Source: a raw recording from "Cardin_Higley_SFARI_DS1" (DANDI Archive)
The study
MeCP2 regulates gene expression; its loss causes Rett syndrome and its excess MECP2 duplication syndrome. The authors compare large-scale neocortical activity in awake, head-fixed control, MeCP2 knock-down and MeCP2 overexpression mice.

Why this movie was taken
It is one of many recordings for that comparison, here male control mouse 105, not chosen for its content. Both hemispheres of dorsal neocortex are seen from above. GCaMP brightens with pooled neural activity; each pixel pools many cells; the authors corrected for blood flow. Left: fluorescence, fixed contrast. Right: dF/F against each pixel's clip mean, -3.0% (black) to +2.9% (white), smoothed; zero is mid-grey. Midline and rear-vein changes are likely residual blood signal; mottling is noise. The clip spans 0 to 59.7 s: 200 frames, each averaging three 10 Hz frames (about 0.3 s). Lines were subsampled and interpolated; motion and bleaching were not corrected. Scale is unrecorded; the view may be rotated or mirrored. No stimulus is listed. Wheel speed (2 s means) is 32-43 cm/s until 10 s, 0 at 12-14 s, then variable, with lows near 32-36 and 44-50 s and 30 at the end. Face movement stays at 33-49 on a 0-100 session scale.

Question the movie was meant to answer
How does pooled cortical activity vary across space and time in a control mouse, and does it vary with running or face movement?

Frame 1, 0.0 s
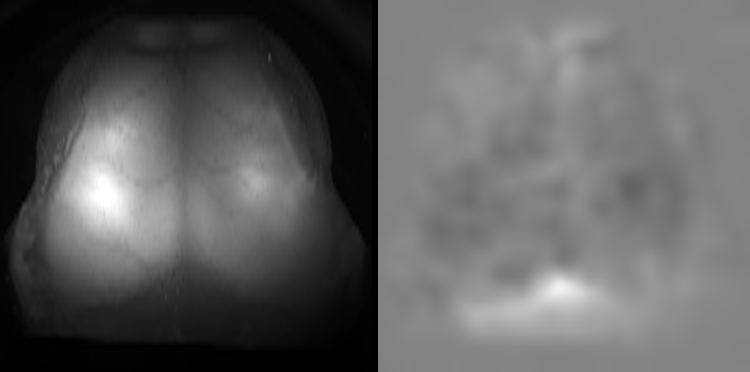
The dorsal neocortex of an awake, head-fixed mouse is working as two connected hemispheres, with motor areas toward the nose, somatosensory areas in the middle and to the sides, and visual and retrosplenial areas behind. When neurons fire, calcium enters them and GCaMP brightens; each pixel pools many cell bodies, dendrites and axons, so the signal rises most when local populations fire together. Thalamic input, callosal and other long-range connections, and neuromodulators such as acetylcholine and noradrenaline normally coordinate these areas and shift them with arousal and movement. This control animal shows how far activity follows running and facial movement when MeCP2 levels are unaltered.

At this moment the mouse is running fast, yet its cortex sits close to or slightly below its clip average, with weak, patchy dips over the middle and lateral areas of both hemispheres and no strongly active region. Running therefore is not accompanied here by a cortex-wide rise, perhaps because the initial response to running onset has already passed. The strong rise along the rear margin lies over the large venous sinuses, so it is probably residual blood signal. The steady brightness difference between hemispheres more likely reflects GCaMP expression or illumination than activity.

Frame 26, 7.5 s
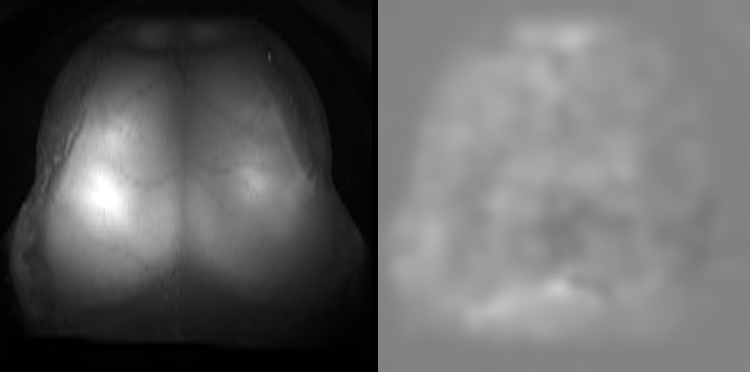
The cortex keeps fluctuating while the mouse runs fast throughout, so wheel speed alone does not set the pooled activity. Within seconds, both hemispheres move from slightly below average to a frontal and lateral rise near 2.4 s, stronger in the brighter hemisphere, and then to a weak shared low at 4.2 s. Near 5.1 s the middle and lateral areas dip on both sides while frontal areas stay slightly raised, and by 5.4-6.0 s both hemispheres rise broadly, to about 1.4% in frontal areas. At 6.3 s a patch stands out over probable somatosensory cortex in the dimmer hemisphere only, near the site of the earlier dip. By 6.9 s the middle areas are low again on both sides, and by 7.5 s most cortex is weakly raised.

The paired dip suggests shared drive, probably callosal, thalamic or neuromodulatory; the one-sided patch suggests local input, perhaps from limbs or whiskers, though the movie cannot identify it. Brain movement is too small to make this patch, but these are changes of about 1%, so residual blood signal could contribute. The low state at 0.0 s now looks more like one trough in this fluctuation than the aftermath of running onset.

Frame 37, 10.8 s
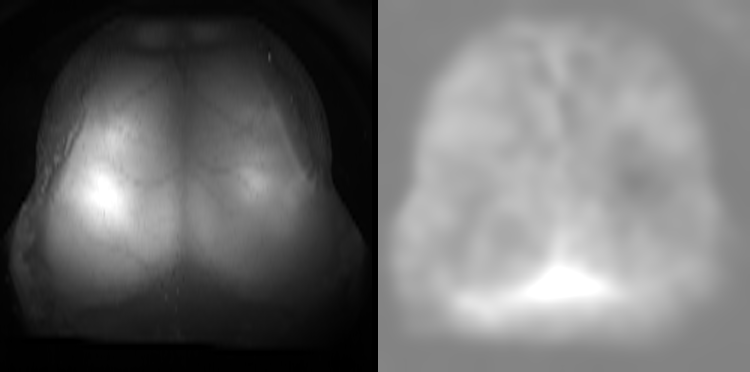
The cortex swings from mixed regional activity into a broad, two-sided rise as the fast run nears its end. At 8.1 s lateral areas dip relative to their surroundings in both hemispheres; by 9.0 s a weak patch rises over probable motor-somatosensory cortex in the brighter hemisphere only, and by 9.6 s much of the cortex is back near or below average. Both hemispheres then climb to a peak at 10.5 s and are already easing at 10.8 s. Shared arousal or motor drive around slowing could explain this, but similar rises came during steady running, and the 2 s speed averages cannot fix when the mouse slowed.

One site in the dimmer hemisphere stays near average at 10.2 and 10.8 s while the cortex around it rises, close to where the 6.3 s patch appeared. Brain movement is too small to mimic this, so local suppression or a local change in blood is more likely.

The rear sinus flares at 8.1-8.4 and 10.5-10.8 s, changing within about 0.6 s. That speed suggests venous pressure more than slow vessel dilation, and may inflate the broad rise.

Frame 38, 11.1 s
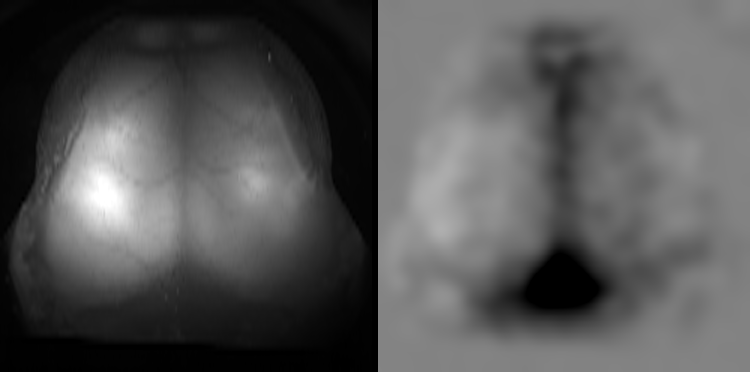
The large veins now dominate the change: within about 0.3 s, the rear sinus confluence flips from its strong rise to below the -3% limit, and the sagittal sinus darkens along the midline to its frontal branches. Neurons beside the midline are unlikely to trace the vessels so closely. More probably, blood refilled these thin-walled sinuses and absorbed more light, as pressure inside the chest, abdomen or skull changed while the mouse slowed or shifted posture. The brain itself keeps its place, so movement does not explain the flip; imperfect blood correction could change its size or even its sign.

The cortex loses its broad rise at the same moment. Lateral areas of the brighter hemisphere stay weakly raised, while most of the other hemisphere falls slightly below average. GCaMP usually decays over several hundred milliseconds, so such a fast, vein-linked reversal strengthens the suspicion that part of the 10.8 s rise was vascular. The local low in the dimmer hemisphere no longer stands out.

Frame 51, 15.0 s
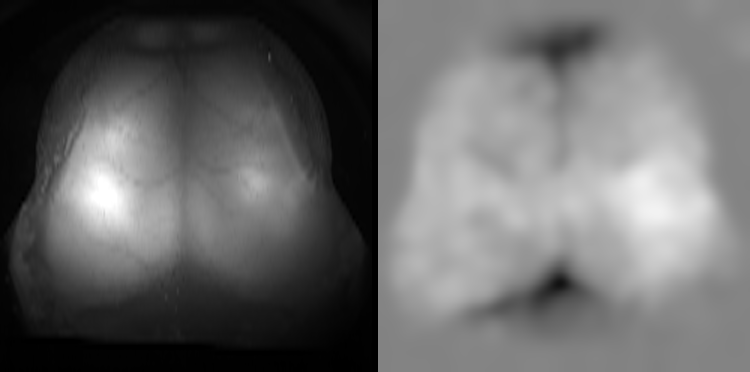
The cortex keeps swinging between low and high states after the mouse stops, so running is not needed for a broad rise. Lateral, probably somatosensory, cortex of the brighter hemisphere is raised by about 1% at 11.4-11.7 s. By 12.3 s probable motor and medial somatosensory areas dip on both sides while the lateral margins stay slightly raised. Both hemispheres then rise at 13.2 s with the wheel still, dip again through 14.4 s, and rise more strongly at 15.0 s. Shared arousal or ongoing facial movement could drive these swings.

The 15.0 s peak covers lateral, probably somatosensory, cortex of the dimmer hemisphere, so local input may add to the shared rise. Whisker or limb movement is possible, and running resumes at some point between 14 and 16 s, so this rise may accompany it.

The rear sinus stays dark for over 3 s, favouring sustained venous filling over a single jolt. It remains dark during the 13.2 s rise but shrinks then and at 15.0 s, so residual blood signal may still add to both rises. The local low in the dimmer hemisphere returns with a weaker partner opposite, which favours shared medial suppression; brain movement is too small to create it.

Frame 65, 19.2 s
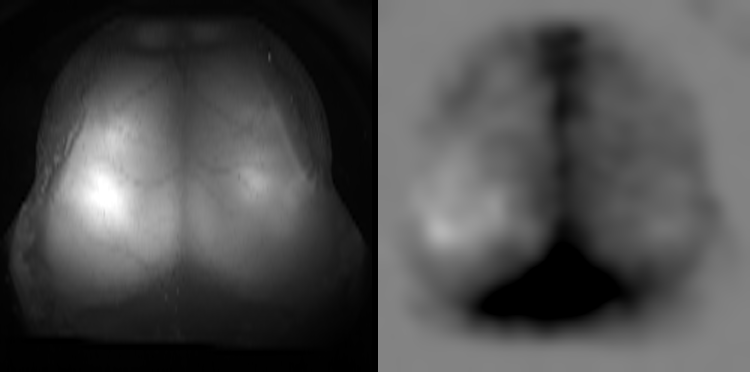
The cortex peaks, falls and rises twice more within about 4 s, now while wheel speed is variable. The 15.0 s rise was not yet the peak: by 15.6 s both hemispheres are strongly raised. Frontal and lateral areas then fall below average by 16.8-17.1 s, while posterior areas stay nearer average. A second two-sided rise peaks at 17.7 s, weakens at 18.3 s and returns at 18.6 s. Shared arousal or movement-related drive could produce such swings.

The rear sinus brightens with the first two peaks, so residual blood signal probably enlarges them. It dips dark at 18.3 s and is still slightly dark when the cortex rises again at 18.6 s. By 19.2 s the rear and sagittal sinuses are strongly dark, probably refilled with blood, and most cortex is low. Lateral, probably somatosensory, cortex of the brighter hemisphere stays raised against this trend, which favours local neural activity.

At 15.3-15.6 s a focal peak stands out in the dimmer hemisphere, close to its recurring low site and on a spot of bright GCaMP. Brain movement and focus changes are too small to make it. Neurons there may swing strongly, and dense GCaMP expression probably makes the swing easier to see.

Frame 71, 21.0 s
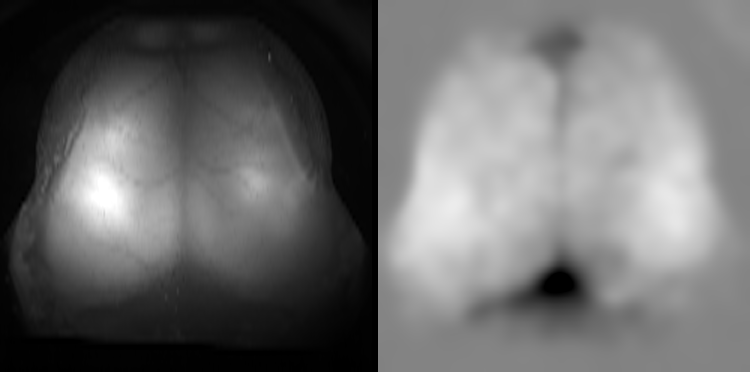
The cortex climbs from a low, patchy state into one of its broadest two-sided rises so far, starting at the lateral margins. The one-sided lateral activity at 19.2 s fades by 19.8 s, while medial, probably motor-somatosensory, areas dip first in the dimmer hemisphere and then on both sides by 20.4 s. Lateral, probably somatosensory, areas strengthen on both sides by 20.7 s, and within another 0.3 s nearly all visible cortex is raised. Whisker or facial input could recruit lateral areas first, with arousal-related drive then spreading activity, but no wheel or face event here can be tied to it.

The rear sinus is still strongly dark when the lateral rise begins, which favours neural activity. It shrinks sharply as the rise becomes global and the sagittal sinus fades, so venous emptying may enlarge that last step. The recurring low site now has a clear partner opposite, favouring shared medial suppression.

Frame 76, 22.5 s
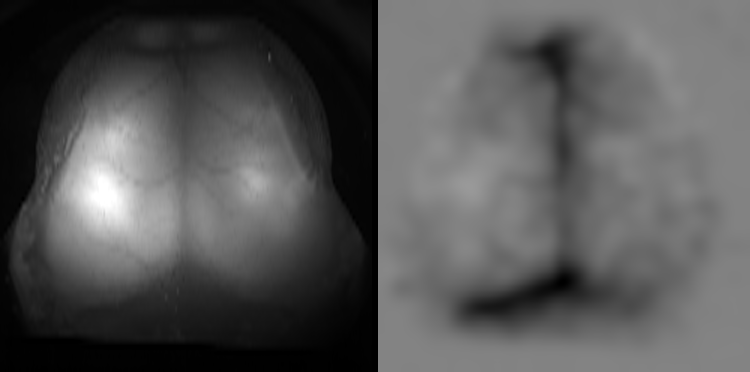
The cortex reaches the clip's strongest two-sided rise so far, and its focus moves backward as it peaks. At 21.3 s nearly all areas are strongly raised, most of all lateral, probably somatosensory, cortex of the dimmer hemisphere; by 21.6 s posterior, probably visual and retrosplenial, areas lead on both sides. They remain highest at 21.9 s as the rest falls, and by 22.2 s most cortex is near average. Sequential recruitment, or a travelling wave under shared arousal drive, could produce this order, though no wheel or face event can be tied to it.

The rear sinus loses its dark signal as the peak forms, so blood may enlarge the rise. But the cortex falls before the rear and sagittal sinuses darken strongly at 22.5 s, and over about 0.6 s, compatible with GCaMP decay; this favours a largely neural event. The later frontal dip coincides with that probable venous refilling, so it is less secure.

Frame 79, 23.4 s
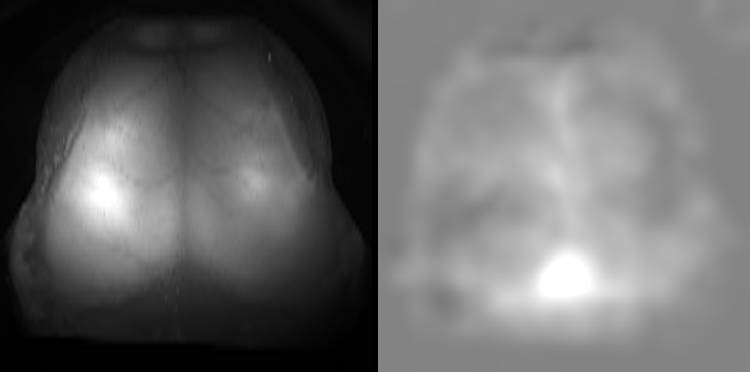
The large veins swing from probable filling to emptying within about 0.9 s, while the cortex makes only a modest two-sided rise. The sagittal sinus loses most of its dark signal by 22.8 s, and the rear confluence brightens from 23.1 s to beyond +2.9% at 23.4 s. The frontal branches and one rear limb clear later, so the veins do not change as one unit; falling venous pressure fits, and the paired light and dark spots at the confluence at 22.8 s probably mark branches emptying at different times.

The frontal dip disappears as the sagittal sinus clears, strengthening the suspicion that it was partly vascular. Medial cortex rises on both sides by 23.1 s, but the midline brightening at 23.4 s makes its neural share uncertain. Lateral, probably somatosensory, cortex of the brighter hemisphere instead dips slightly relative to its surroundings, suggesting a local fall in activity or a local change in blood, since brain movement is too small to produce it.

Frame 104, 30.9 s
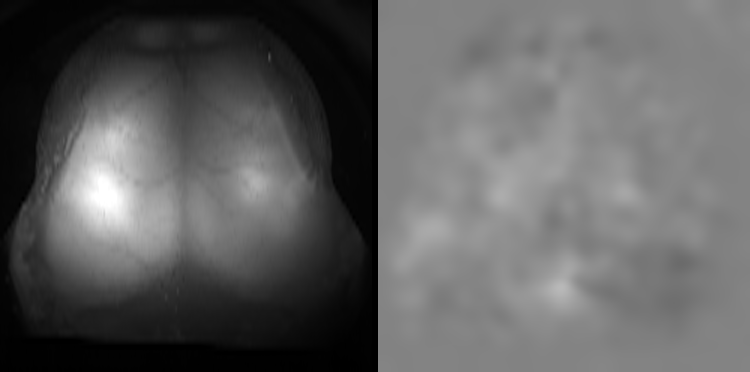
The cortex passes through local and shared states, first alongside strong venous brightening and then with quieter veins. Both hemispheres rise together to about 1.3% at 24.3 s while the rear sinus exceeds +2.9%, so blood signal probably inflates that rise; patches in probable somatosensory cortex remain on both sides at 24.6 s. By 25.8 s most of both hemispheres is low, especially lateral cortex of the dimmer one, yet a patch of probable sensorimotor cortex in the brighter hemisphere is raised by about 1.6%. One-sided limb or whisker input could drive it. It lies where GCaMP is brightest, but brain movement and focus changes are too small to make it, and its forward, medial spread favours neural activity.

Frontal and lateral areas rise on both sides at 27.0 s, nearly all cortex follows at 27.3 s, and most is near average by 28.5 s. Another broad rise starts at 29.1 s with the rear sinus almost neutral, peaks at 29.4 s as the sinus brightens, and is strongest in probable sensorimotor areas of both hemispheres. Its start favours a neural origin, while blood signal probably adds to its peak. The cortex is slightly low at 30.6 s and near average at 30.9 s. Changing arousal or facial movement could link these states, but no specific behaviour can be tied to them.

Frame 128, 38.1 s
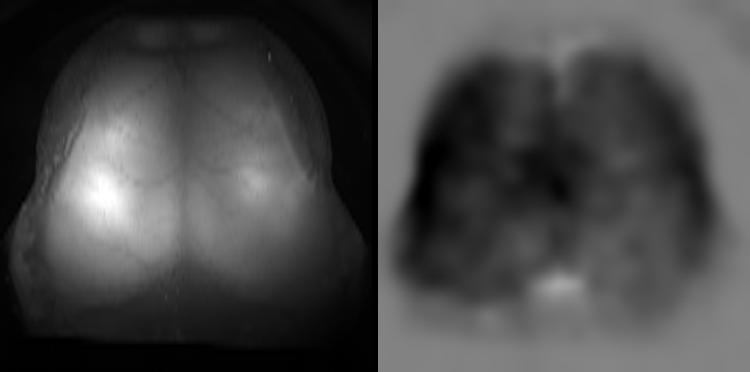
The cortex passes from broad rises to the deepest two-sided low so far as wheel speed dips and then varies. At 32.1 s nearly all areas are raised, medial posterior cortex least. At 33.0-33.3 s activity concentrates in lateral, probably somatosensory, cortex of the brighter hemisphere, with a weaker partner opposite, before frontal and lateral areas of both hemispheres rise at 33.6 s. The rear sinus is dark then, and the raised frontal cortex at first stops at the midline, so one hemisphere's neurons probably respond first and more strongly, perhaps to limb or whisker input. At 34.8 s the dimmer hemisphere instead shows a sensorimotor patch.

Frontolateral areas of both hemispheres dip by 34.5 s and are lowest at 35.4 s. Both hemispheres then rebound to a brief rise at 36.6 s, strongest in sensorimotor cortex of the brighter one, while the large veins brighten strongly and probably inflate it. The cortex next falls by almost 3% in 1.5 s, and by 38.1 s almost all of it is low, most deeply along the lateral margins and central midline. A shared loss of arousal or thalamic drive could explain this. The rear sinus only returns to near its own average, arguing against general venous filling, but increased blood in cortical tissue could deepen the low. Neither the wheel averages nor the steady face signal identifies a trigger.

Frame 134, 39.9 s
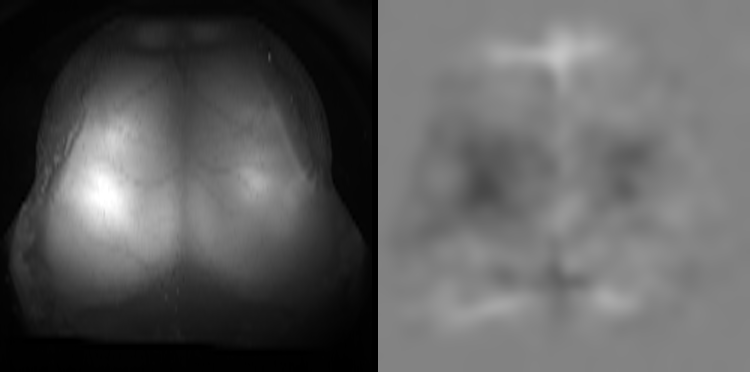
The cortex holds its shared low for about another second, then recovers quickly but unevenly. Both hemispheres stay about 2% low through 39.0 s. By 39.3 s the dimmer hemisphere has recovered about halfway while the other lags; both slip slightly again at 39.6 s, and by 39.9 s most cortex is near average. Returning arousal or thalamic drive could lift both hemispheres, although no behavioural trigger can be identified.

The rear sinus goes from near neutral to dark only after the cortex is already low, and is still dark as recovery begins. Cortical and sinus signals therefore separate, which favours a neural contribution, without excluding blood changes within cortical tissue.

Probable sensorimotor areas on both sides recover last: paired lows stand out at 39.3 s, deepen at 39.6 s along with the rear sinus, then weaken. Shared local suppression could cause this, perhaps through callosal or thalamic connections. Both lows lie on spots of bright GCaMP, where dense expression may make local swings stand out, but brain movement and focus changes are too small to create them.

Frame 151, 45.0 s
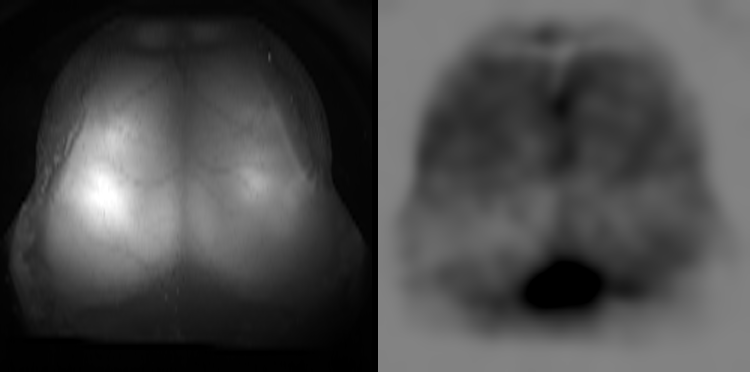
The cortex's recovery is brief: frontal and sensorimotor areas are low again on both sides by 40.8 s, while posterior, probably visual, areas stay near average. By 41.4 s the low has spread backward and laterally and is at its deepest, and at 41.7 s it is strongest over probable somatosensory cortex of the dimmer hemisphere. The rear sinus is bright then, so general venous filling does not explain it; reduced arousal or thalamic drive could.

Activity then climbs more slowly, with most areas near average by 43.5 s. A weak patch over probable sensorimotor cortex of the brighter hemisphere at 44.1 s suggests local input.

The fall that follows is fast: between 44.7 and 45.0 s the rear confluence drops below -3%, the sagittal sinus darkens and frontal and lateral cortex drops on both sides. Venous refilling probably deepens this low, yet much posterior cortex beside the confluence drops less, so a neural share is plausible. The change falls within a low-speed period, as running slows or stops, but similar lows earlier came without a matching wheel change.

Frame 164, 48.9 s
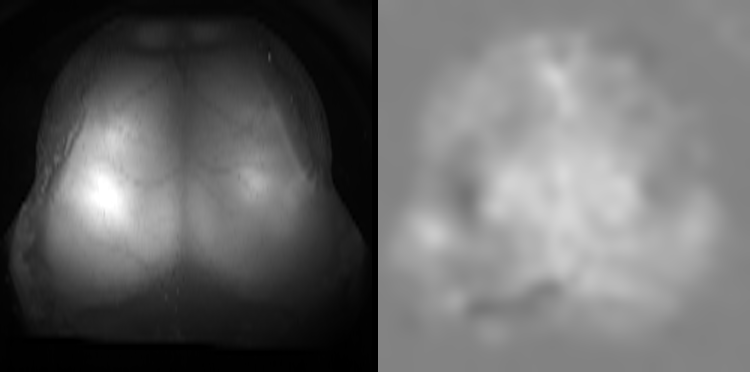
The cortex falls into the deepest two-sided low so far, then reverses into a two-sided rise while wheel speed stays near zero, again separating large swings from running. The frontal low eases by 45.6 s as the rear sinus dark signal shrinks, supporting a venous share. Paired lows remain over probable sensorimotor cortex and deepen as the large veins darken to their frontal branches, until at 47.1 s almost the whole cortex is about 2% low and the veins are at their darkest. Venous filling probably deepens that global low, but the paired sites were low first.

The low lifts within about 0.3 s, and by 47.7 s paired peaks lie at or just medial to the earlier low sites, with posterior cortex near average, while frontal cortex stays low and the sinuses dark. That opposition to the veins favours shared neural activation, perhaps from limb movement, whisking or grooming, or a rebound from suppression. The peaks fade by 48.3 s.

At 48.9 s a broader, medially centred rise appears as the veins clear, so emptying probably inflates it. A dip remains just lateral to the raised patch in the brighter hemisphere; brain movement is too small to cause it, so activity or local blood there is probably lower.

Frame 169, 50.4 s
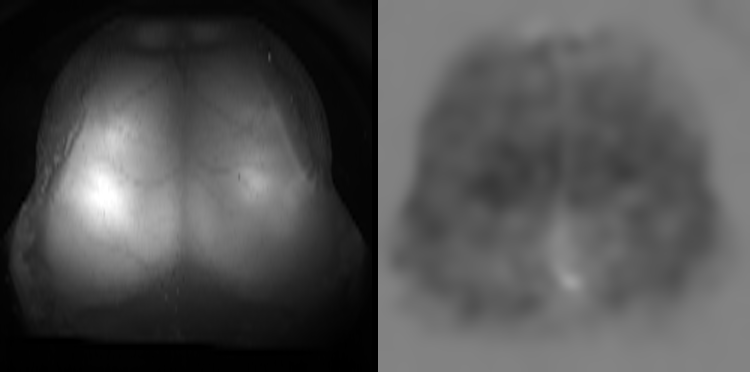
The cortex extends its rise into posterior areas, then drops into a broad two-sided low within about 0.9 s. Paired probable sensorimotor areas peak at 49.2 s while frontal cortex falls back to average; by 49.5 s nearly all cortex is raised, posterior areas most. Sequential recruitment under shared arousal drive could produce this, but one posterior side is already raised at 48.9 s and the sensorimotor areas do not fade first, so it is a weaker case for backward spread than 21-22 s. The two probable olfactory bulbs dip strongly while the cortex rises, and recover by 49.8 s. Reduced bulb activity, perhaps linked to breathing or sniffing, is possible, but so is a change in local blood.

Most cortex nears average by 49.8 s and is clearly low by 50.4 s, deepest in sensorimotor areas. The posterior midline stays bright, so sinus refilling does not explain the fall; withdrawn arousal or thalamic drive is plausible, although tissue blood could deepen it. The low-speed period is ending, but these averages cannot show whether resumed running triggered the low.

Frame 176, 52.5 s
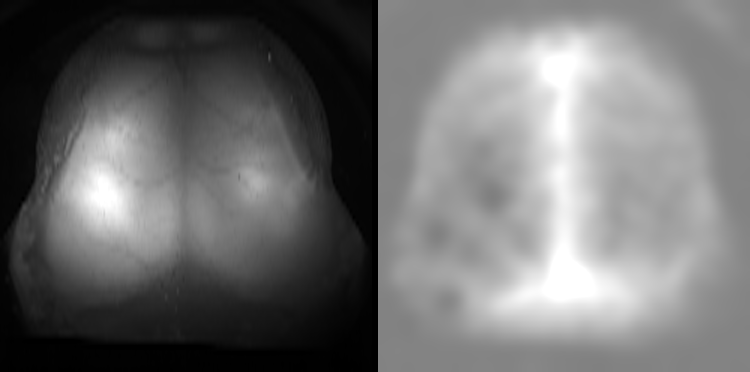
The cortex recovers from one of its deepest lows, but the large veins then change far more than the tissue. At 50.7 s nearly all cortex falls further as the rear sinus loses its bright signal and the frontal midline darkens, so venous filling probably deepens a low that began without it. By 51.0 s the rear sinus has recovered to slightly above average while lateral and sensorimotor cortex stays low, which favours reduced neural drive or tissue blood changes. Most cortex is near average by 51.6 s.

The sagittal sinus and its frontal branches then brighten steadily, and in the last 0.3 s the midline and rear confluence exceed +2.9%. Probable venous emptying, as venous pressure falls or pressure around the veins rises, fits this vessel-shaped surge better than neural firing. The cortical rise is weaker and strongest near veins and margins, so much may be residual blood signal. Sensorimotor cortex of the brighter hemisphere stays near or below average until the surge, suggesting weak local activity. Wheel averages do not identify a trigger.

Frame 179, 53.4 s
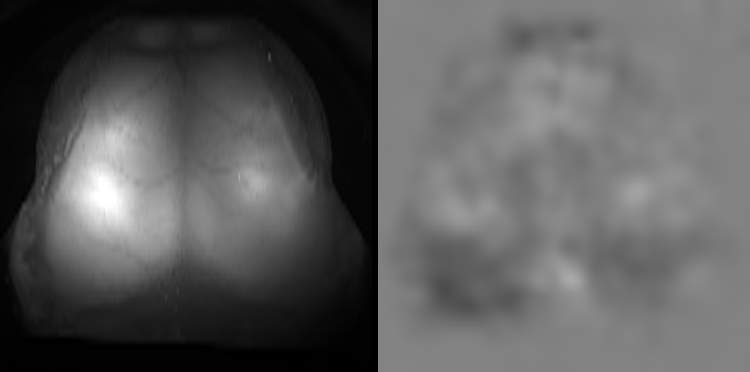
The large veins lose their surge within about 0.3 s, and posterior cortex then separates from frontal cortex. The sagittal sinus and rear confluence fade sharply by 52.8 s, probably as blood refills them, yet lateral cortex of both hemispheres stays raised, most clearly in the dimmer one. Part of the 52.5 s rise was therefore probably neural.

Posterolateral, probably visual, areas fall below average on both sides by 53.1 s while frontal and medial cortex stays raised. The low is deeper first in the dimmer hemisphere, then in the brighter one at 53.4 s, as frontal activity fades. Reduced thalamic or local visual drive could explain this, though tissue blood may contribute. Weak paired sensorimotor patches persist on spots of bright GCaMP, without enough brain movement to create them.

The probable olfactory bulbs dip again, now while cortical activity falls, so their dips do not simply oppose the cortex. No behavioural trigger can be identified.

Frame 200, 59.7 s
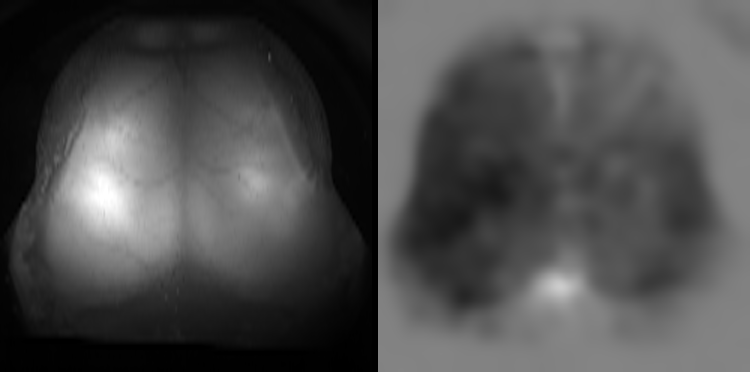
The cortex ends the clip with a fall of about 2.5% in 2 s, from a broad rise to one of its deeper lows. Both hemispheres are already low at 53.7-54.0 s, recover slightly as the sinuses brighten, dip laterally at 55.5 s and are low nearly everywhere at 56.1 s. Nearly all cortex is raised at 57.6 s, although the rear confluence is slightly dark. At 58.8 s the brighter hemisphere's lateral, probably somatosensory, cortex is already low while the other hemisphere stays near average; by 59.7 s both are low, the brighter one more deeply.

The rear sinus is bright throughout this fall, so venous filling cannot explain it. Withdrawn arousal or thalamic drive is plausible, but tissue blood flow normally increases 1-2 s after activity and could deepen the low if imperfectly corrected. Bleaching is too slow. The probable olfactory bulbs brighten until 59.1 s while the cortex falls, then dim, perhaps from separate drive or blood.

The mouse is running at about 30 cm/s here, yet the clip's deepest low, at 47.1 s, came with the wheel still. Across this clip, pooled cortical activity therefore follows running only weakly at best, whereas the rear sinus is consistently brighter at higher wheel speed. Face movement varies too little to test well, and lagged or brief links remain possible.

